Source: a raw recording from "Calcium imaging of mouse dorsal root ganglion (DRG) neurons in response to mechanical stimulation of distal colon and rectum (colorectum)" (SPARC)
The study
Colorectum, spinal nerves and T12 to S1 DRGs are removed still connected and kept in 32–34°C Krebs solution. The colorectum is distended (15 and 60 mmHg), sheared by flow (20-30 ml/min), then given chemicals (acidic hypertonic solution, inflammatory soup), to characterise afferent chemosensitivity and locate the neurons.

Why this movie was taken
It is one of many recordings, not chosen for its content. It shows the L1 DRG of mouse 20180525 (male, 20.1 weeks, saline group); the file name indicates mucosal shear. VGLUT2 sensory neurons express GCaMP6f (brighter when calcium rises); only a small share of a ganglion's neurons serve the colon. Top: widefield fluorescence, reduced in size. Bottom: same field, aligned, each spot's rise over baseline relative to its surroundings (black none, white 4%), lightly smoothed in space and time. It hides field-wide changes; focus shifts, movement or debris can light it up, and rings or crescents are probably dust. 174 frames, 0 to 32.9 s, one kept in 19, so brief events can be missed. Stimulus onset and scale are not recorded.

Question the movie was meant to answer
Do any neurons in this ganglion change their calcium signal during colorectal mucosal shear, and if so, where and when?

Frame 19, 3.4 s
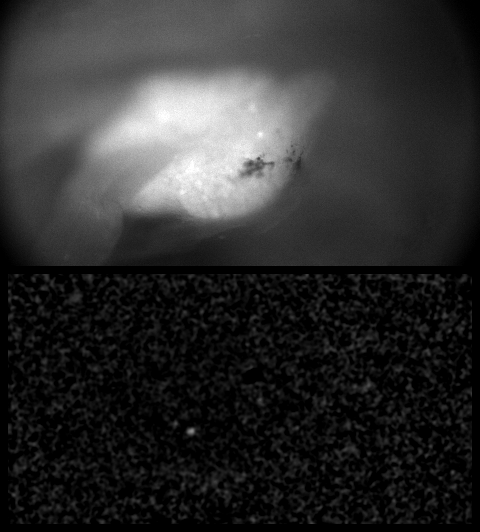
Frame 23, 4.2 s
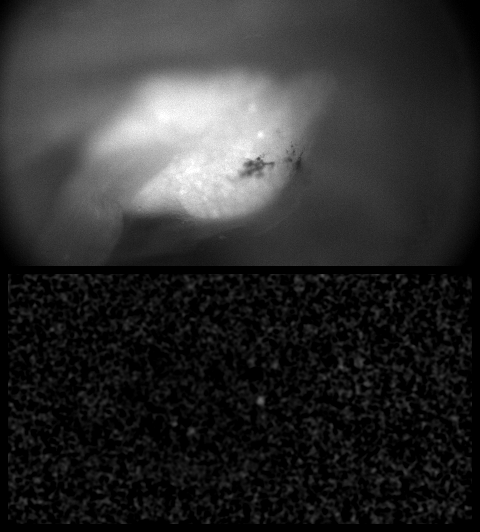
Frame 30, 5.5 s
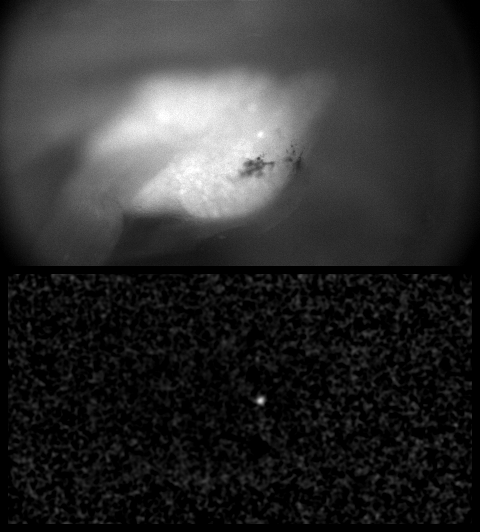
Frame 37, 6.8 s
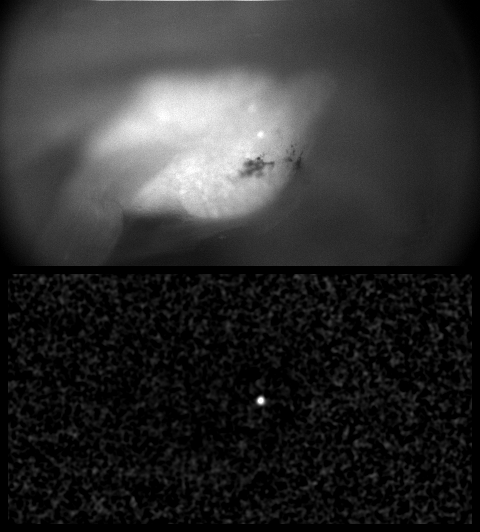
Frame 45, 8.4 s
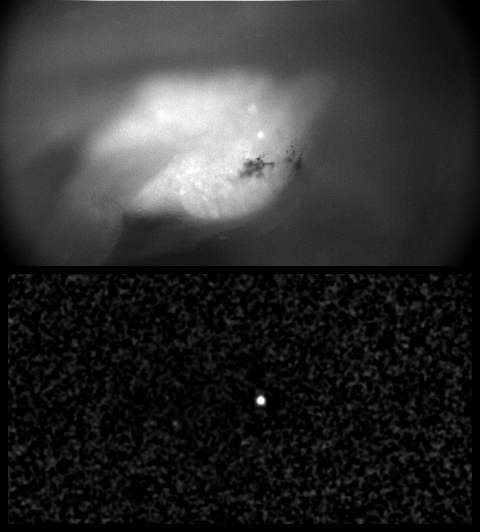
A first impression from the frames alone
One neuron fires three abrupt calcium transients: one alone, then a pair about 1 s apart after some 23 s of silence. Seen: a compact soma-sized rise appears at 3.4 s, peaks near 3.6 s and is gone by about 5.5 s. The same place lights again at 26.6-26.8 s and 27.4-27.8 s, each time falling by about half or more within roughly half a second, while neighbours stay dark. Established: spikes invading a DRG soma raise GCaMP6f quickly and the signal then decays over about a second. Inference: this is the only cell here with a spike-like time course, so it is the best candidate for a mechanically driven afferent. Its grouping could mean intermittent deformation of its ending (flow turbulence or a gut contraction) or intrinsic bursting. One frame in 19 was kept, so each event may hide several spikes.

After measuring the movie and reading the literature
Few single spikes in one sensory neuron
One nerve cell in the ganglion really flashes three times, each flash looking like a single nerve impulse, but nothing ties the flashes to fluid flow, and the same cell also flashes twice in a recording that was probably of gut stretching.

What drove this cell cannot be tested here: there are no stimulus times, no recording without a stimulus and no repeat of shear at this focus. What can be tested is whether the flashes are real and what kind of event they are.

A sensory neuron's cell body brightens briefly when an impulse from its ending invades it. The first reader saw one soma do this at 3.4 s and twice near 27 s. All three flashes are real. They are in the raw fluorescence, even before alignment, so the smoothing of the lower panel did not make them. Each rises by 3-4% within one kept frame at the same spot and fades with a time constant of about 0.5-0.8 s. None of 400 control patches matched it (maximum 1.8%), though pigment edges, which I left out of the controls, show abrupt rises as large, probably from motion. The soma is not on such an edge, and its last two flashes come while the tissue is still. "Neighbours stay dark" is only roughly right: one glows slowly and another starts rising near 3 s.

The spike reading holds as an inference. The laboratory reports single-spike transients above 3% within 200 ms lasting about 1.3 s, and matched them to intracellular spikes. The three flashes are nearly equal, 3.5, 3.8 and 3.8% after removing the overlap, as expected for one impulse each; a fast doublet could still hide between kept frames.

The mechanical reading is not established. In the distension recording at the same focus this soma fires twice more, at about 31.4 and 33.1 s, in the last of four motion episodes resembling the published 5-s pressure steps. But the tissue was drifting then, the clock is inferred and there are two spikes. In the shear movie the first spike follows the start of small jitter; the cell is then silent through most of that disturbance and fires its pair in quiet. The other two shear movies show no such jitter, so it does not mark flow. Five spikes in two half-minute recordings fit sparse ongoing firing as well, and the cell may not serve the colon. One pair does not show bursting. Four recordings at other focal planes show nothing here, probably because the cell is out of focus.

The finding is ordinary. The nearest paper, PMC7991386, says shear usually evokes spikes below 2 Hz seen one by one; PMC6513768 notes that colorectal afferents may fire only a few spikes. What is left is a detail: one soma firing in both recordings. The full-rate file and valve times would decide.

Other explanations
1. Movement or focus artefact, about 4%. For: jitter is raised over about 2-14 s, covering event 1; lyr3_1 drifts by about 1.5 px during its two spikes; high-contrast pigment edges show abrupt rises up to 3.47% in the main movie and 6.33% in lyr3_1. Against: the pair occurs during stillness, centroid fixed, decay exponential-like, and 0 of 400 control discs off the pigment match it in either movie (maximum 1.8% and 2.27%).
2. Debris or an illumination flicker, about 1%. Against: the same soma 5 times in two recordings, with no field-wide change at the three main-movie events.
3. Two overlapping somata, about 4%. For: in lyr3_1 a separate cell about 6 px above is strongly active. Against: its position stays dark in the main movie and the centroids of the three events coincide.
4. Intrinsic bursting, about 10%. Against: one pair at 1 s spacing is not a burst pattern.
5. Excitation spreading from the adjacent active cell in lyr3_1, below 5%. Against: in the main movie the soma fires with that cell silent.
6. A neuron not serving the colon, firing on its own, about 35% (a part of the unlocked reading above). Only a small share of the ganglion's cells serve the colon and no spike is tied to a stimulus.

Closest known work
PMC7991386, opened; nearest. Same: laboratory, preparation, indicator, stimuli and thoracolumbar ganglia including L1; single-spike transients above 3% within 200 ms, about 1.3 s long, below 2 Hz during shear. Differs: responses are sorted by stimulus; unlocked sparse firing is not discussed in what I read. Left as new: only that this one soma gives 3 and 2 spikes in two recordings, which is a detail, not a new kind of event.
PMC6513768, opened. Same: GCaMP6f transients matched to single action potentials by intracellular recording, 100 frames/s, a shear example in Figure 3C, and the statement that colorectal afferents may give only a few spikes to a stimulus lasting seconds. Differs: lumbosacral ganglia only.
PMC11017743, opened in part. Same: spontaneous calcium transients in DRG neurons. Differs: in vivo L4, GCaMP6s, pain models, nerve block as the test.
PMC6288476, opened in part. Same: mucosal afferents are generally silent at rest and give a brief burst to light stroking. Differs: a review without imaging of this kind.

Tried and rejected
Tissue motion as a stimulus clock: in the main movie jitter is high over about 2-14 s and low after (medians 0.2-0.4 px against about 0.1 px), but the other two shear movies show only a brief shift at about 2 s, so it does not define flow. Other abrupt cells in all six movies: outside this soma, rises were about as common as sign-reversed falls, apart from a rise in lyr3_1 at 21 s (1.9%), a step at 2.9 s in lyr1_1 (2.1%) and a weak pair of blips at one spot in lyr1_2. Melanocyte patch: abrupt rises there exceed the control limit in both layer-3 movies; pigment edges moving is the likely cause, but no cell there was tested separately. Soma at other focal planes: nothing above noise, not a fair test. Processing as a source: the bottom panel is smoothed in time and detrended, but the events are in unregistered raw discs too. Frame skipping cannot create the rises, but it can hide doublets and further spikes, so "silence" means none seen in the kept frames.

